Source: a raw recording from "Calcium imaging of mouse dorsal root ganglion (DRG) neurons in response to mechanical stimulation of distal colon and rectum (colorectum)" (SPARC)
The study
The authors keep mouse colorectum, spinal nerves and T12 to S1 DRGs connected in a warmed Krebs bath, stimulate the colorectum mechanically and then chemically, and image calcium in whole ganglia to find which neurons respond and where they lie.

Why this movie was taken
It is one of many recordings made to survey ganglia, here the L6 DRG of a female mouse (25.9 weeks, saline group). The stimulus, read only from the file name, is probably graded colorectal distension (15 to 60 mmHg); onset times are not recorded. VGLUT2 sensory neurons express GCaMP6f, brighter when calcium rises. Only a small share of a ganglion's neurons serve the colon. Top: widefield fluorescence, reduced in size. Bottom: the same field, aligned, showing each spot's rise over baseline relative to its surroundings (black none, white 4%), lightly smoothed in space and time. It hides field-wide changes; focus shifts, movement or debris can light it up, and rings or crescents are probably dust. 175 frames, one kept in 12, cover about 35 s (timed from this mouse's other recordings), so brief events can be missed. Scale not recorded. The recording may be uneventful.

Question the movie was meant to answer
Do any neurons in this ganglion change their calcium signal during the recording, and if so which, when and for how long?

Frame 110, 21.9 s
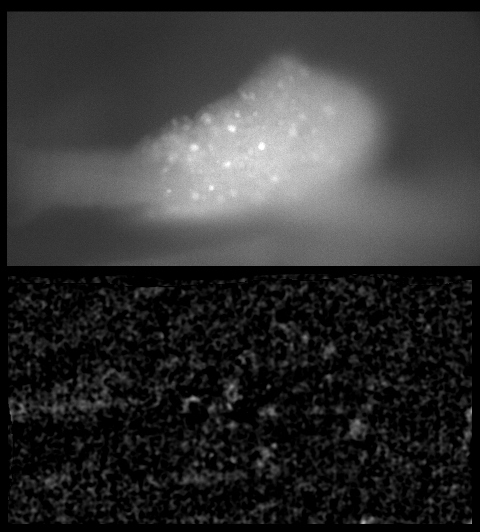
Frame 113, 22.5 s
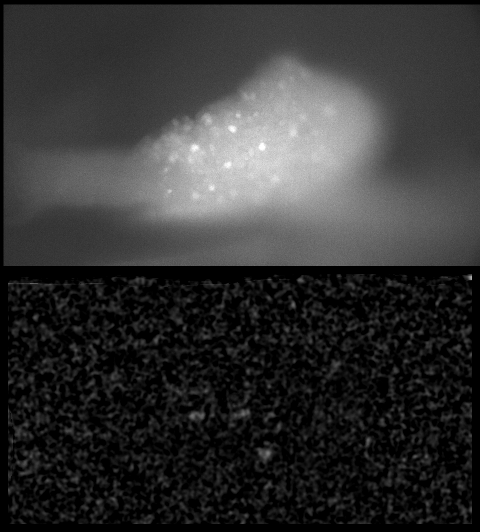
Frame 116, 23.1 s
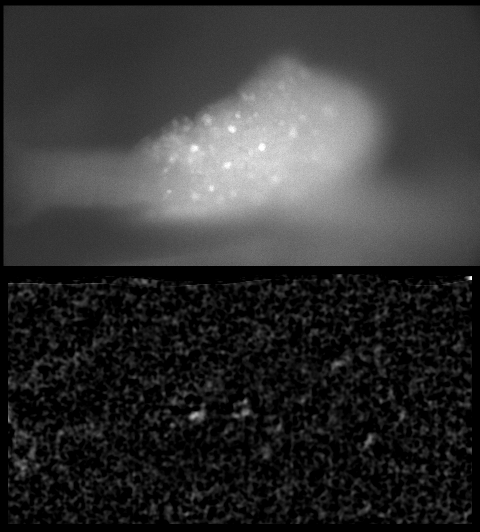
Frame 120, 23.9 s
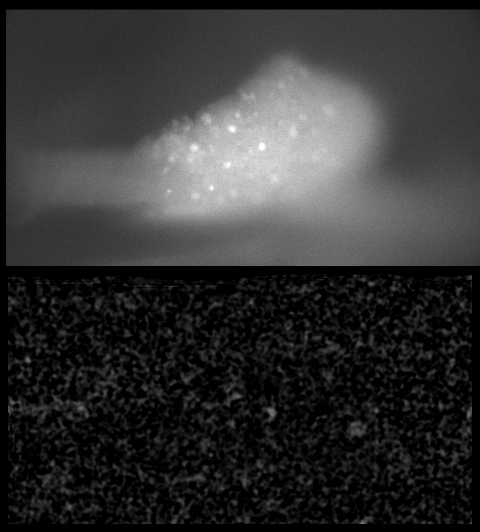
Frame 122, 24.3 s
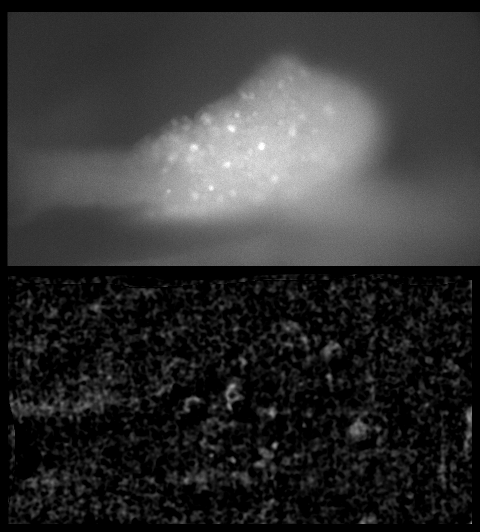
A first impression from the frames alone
Responds late and weakly in the third displacement, promptly and strongly in the fourth, and decays after each return. It begins about 2 s into the third displacement at under 2%, but near the start of the fourth, reaching close to 4% and holding until the ganglion returns at about 29 s. It stays in place when displacement signals vanish and then fades with the tissue still. This fits a high-threshold stretch-sensitive afferent. The change in latency could reflect higher pressure, slow wall stretch reaching threshold, or sensitisation by the previous step only about 1.5 s earlier. Pressure is inferred, not recorded.

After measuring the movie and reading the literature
A gut nerve cell's threshold differs between recordings
One sensory nerve cell lit up weakly and late in the third of four presumed gut-stretching steps and strongly and quickly in the fourth, and in two other recordings of the same ganglion it already answered the second step, so its threshold was not fixed.

What cannot be tested comes first: pressure, run order and colonic identity are not recorded, so cause and mechanism stay open.

The first reader saw a spot brighten late and weakly in one tissue displacement and fast and strongly in the next. It is a real calcium signal from one neuron. It is silent in the first two displacements, rises 2.2 s into the third in two roughly 2% bursts, rises within 0.2-0.8 s in the fourth to about 4%, and decays with the tissue still. None of 593 random positions gave its tail signal. The plain average over step 3 is not beyond chance; its late rise and tail are (0 of 464). Nearby bright spots follow displacement only.

Processing did not make this. I used the upper fluorescence panel, re-registered, with three disc sizes, not the smoothed lower panel. That panel is reduced in size and one frame in 12 is kept, so burst shape and latencies finer than 0.2 s are uncertain. Focus scales all steps alike and cannot remove one.

The epochs fit the published four 5-s pressure steps. Lyr1 to Lyr4 are recordings of the same ganglion at different focus. The same cell answers step 2 in Lyr1 and Lyr2 (0 of 465 and 0 of 471 random discs as large) and not in Lyr3 or main (66% and 32% as large). In Lyr1 only post-return tails show it, and identity there is inferred from image shift. In Lyr2 it also answers step 1 weakly, so a fixed high-threshold label fails. Time to half-plateau shortens over steps in Lyr2 (2.2, 1.6, 0.8, 0.6 s), Lyr3 and main, though for Lyr3 this depends on disc size. Latency is thus not set by step number alone. Distance above a threshold that differs between recordings explains this best; sensitisation by the previous step may add.

If layer number is run order, this cell lost sensitivity while displacement fell, so a weaker stimulus is a serious rival. Against it, two other neurons gain a step-2 response from Lyr2 to Lyr3: of three cells compared, one loses and two gain. One of the two may only have come into focus and the other lies beside a bright cell. S1 shows no such pattern; T12 was not usable.

The nearest papers classify cells by pressure (PMC6513768; PMC7991386). I found no run-to-run comparison of one cell there. Repeated series in skin afferents were stable on average (PMC5117853). The response is ordinary; the differing first step is a small lead, from one cell in one mouse.

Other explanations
1. Movement, focus or dust: under 5% for the signal. For: epochs coincide with displacement; the cell is blurred in main. Against: silent in step 2 of main, nearly as displaced as step 3; decays in still tissue; null tests; sharp in Lyr2 and Lyr3.
2. Sensitisation by the previous step: about 20%. For: half-times shorten, Lyr2 2.2/1.6/0.8/0.6 s, Lyr3 1.6 then 0.8, main 2.4 then 0.8. Against as sole cause: it cannot explain why Lyr3 and main lose step 2. Not separable from rising pressure within a run.
3. Slow wall stretch or tone reaching threshold: about 40%, compatible with the best explanation. For: onset late under steady displacement. Wall strain not measured.
4. Weaker delivered stimulus in later runs: about 25%. For: net step-4 border displacement falls, about 9, 8, 7 and 6 px from Lyr1 to Lyr4. Against: two other neurons go the opposite way from Lyr2 to Lyr3. B (step-2 tail 0.61%, 8% of null discs as large, to 3.08%, 0 of 467) and C (0.60%, 8%, to 2.34%, 0 of 467). So of 3 cells compared, 1 loses and 2 gain. But C may only come into focus, and B lies beside a brighter cell.
5. Contraction-driven or spontaneous activity coinciding: about 8%. For: bursts with a gap near frames 106-108 in both Lyr3 and main. Against: step 4 locked in three runs.
6. Non-colonic neuron or nerve pulling: about 10%. Against: step 2 without response in main at 10.2 px against 11.2 px in step 3. No label.

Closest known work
Nearest: PMC6513768 (opened, in passages): same group and preparation, 791 lumbosacral colorectal neurons, 18.2% of L6 ones high-threshold muscular, focal planes 50 um apart. Same: graded-distension responses and classes. Left as new: one neuron whose first responding step differs between recordings; no passage on this was found.
PMC7991386 (opened, in passages): same protocol and classes; same gap.
PMC5117853 (opened, in passages): GCaMP3 in L6 skin afferents; ascending forces repeated at 30-min intervals were stable on average (32 cells) and vehicle controls changed far less than inflamed cells. Differs in organ, interval and outcome; it speaks against large spontaneous change.
PMC3791392 (opened): stretch-activated colonic endings; nothing on threshold shift in the passages read.
PMC5298880 (opened): human rectal afferents, reproducible on repeated probing; also against.
PMC7712199 (opened, no match). PMC8953691 and PMC6971316: abstracts only.

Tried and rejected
Neuron B was first set aside because its step signal moves with displacement; the displacement-free tail shows it is real in Lyr1 (step 4), Lyr2 (step 4) and Lyr3 (step 2), but it stays secondary. Neurons B and C show nothing in main, and C nothing in Lyr1; loss of focus is the likely reason, so they are not counted there. Neuron D (268,119) is bright in main only. A cell at (355,94) in Lyr1 was not tracked. A Lyr1 match at (265,180) was the bright neighbour. Simultaneous two-camera recording of Lyr2 and Lyr3 rejected: timing and sizes differ. The step means in Lyr1 (-0.9, -0.4, 0.3% in steps 2-4) show no response; only tails do. The strict-onset rule gave Lyr2 step 2 a latency of 0.0 s, so 'slow' there means a slow rise to half-plateau (1.6-2.2 s), not a late start. The first script of the robustness test crashed after Lyr2 and was rerun.

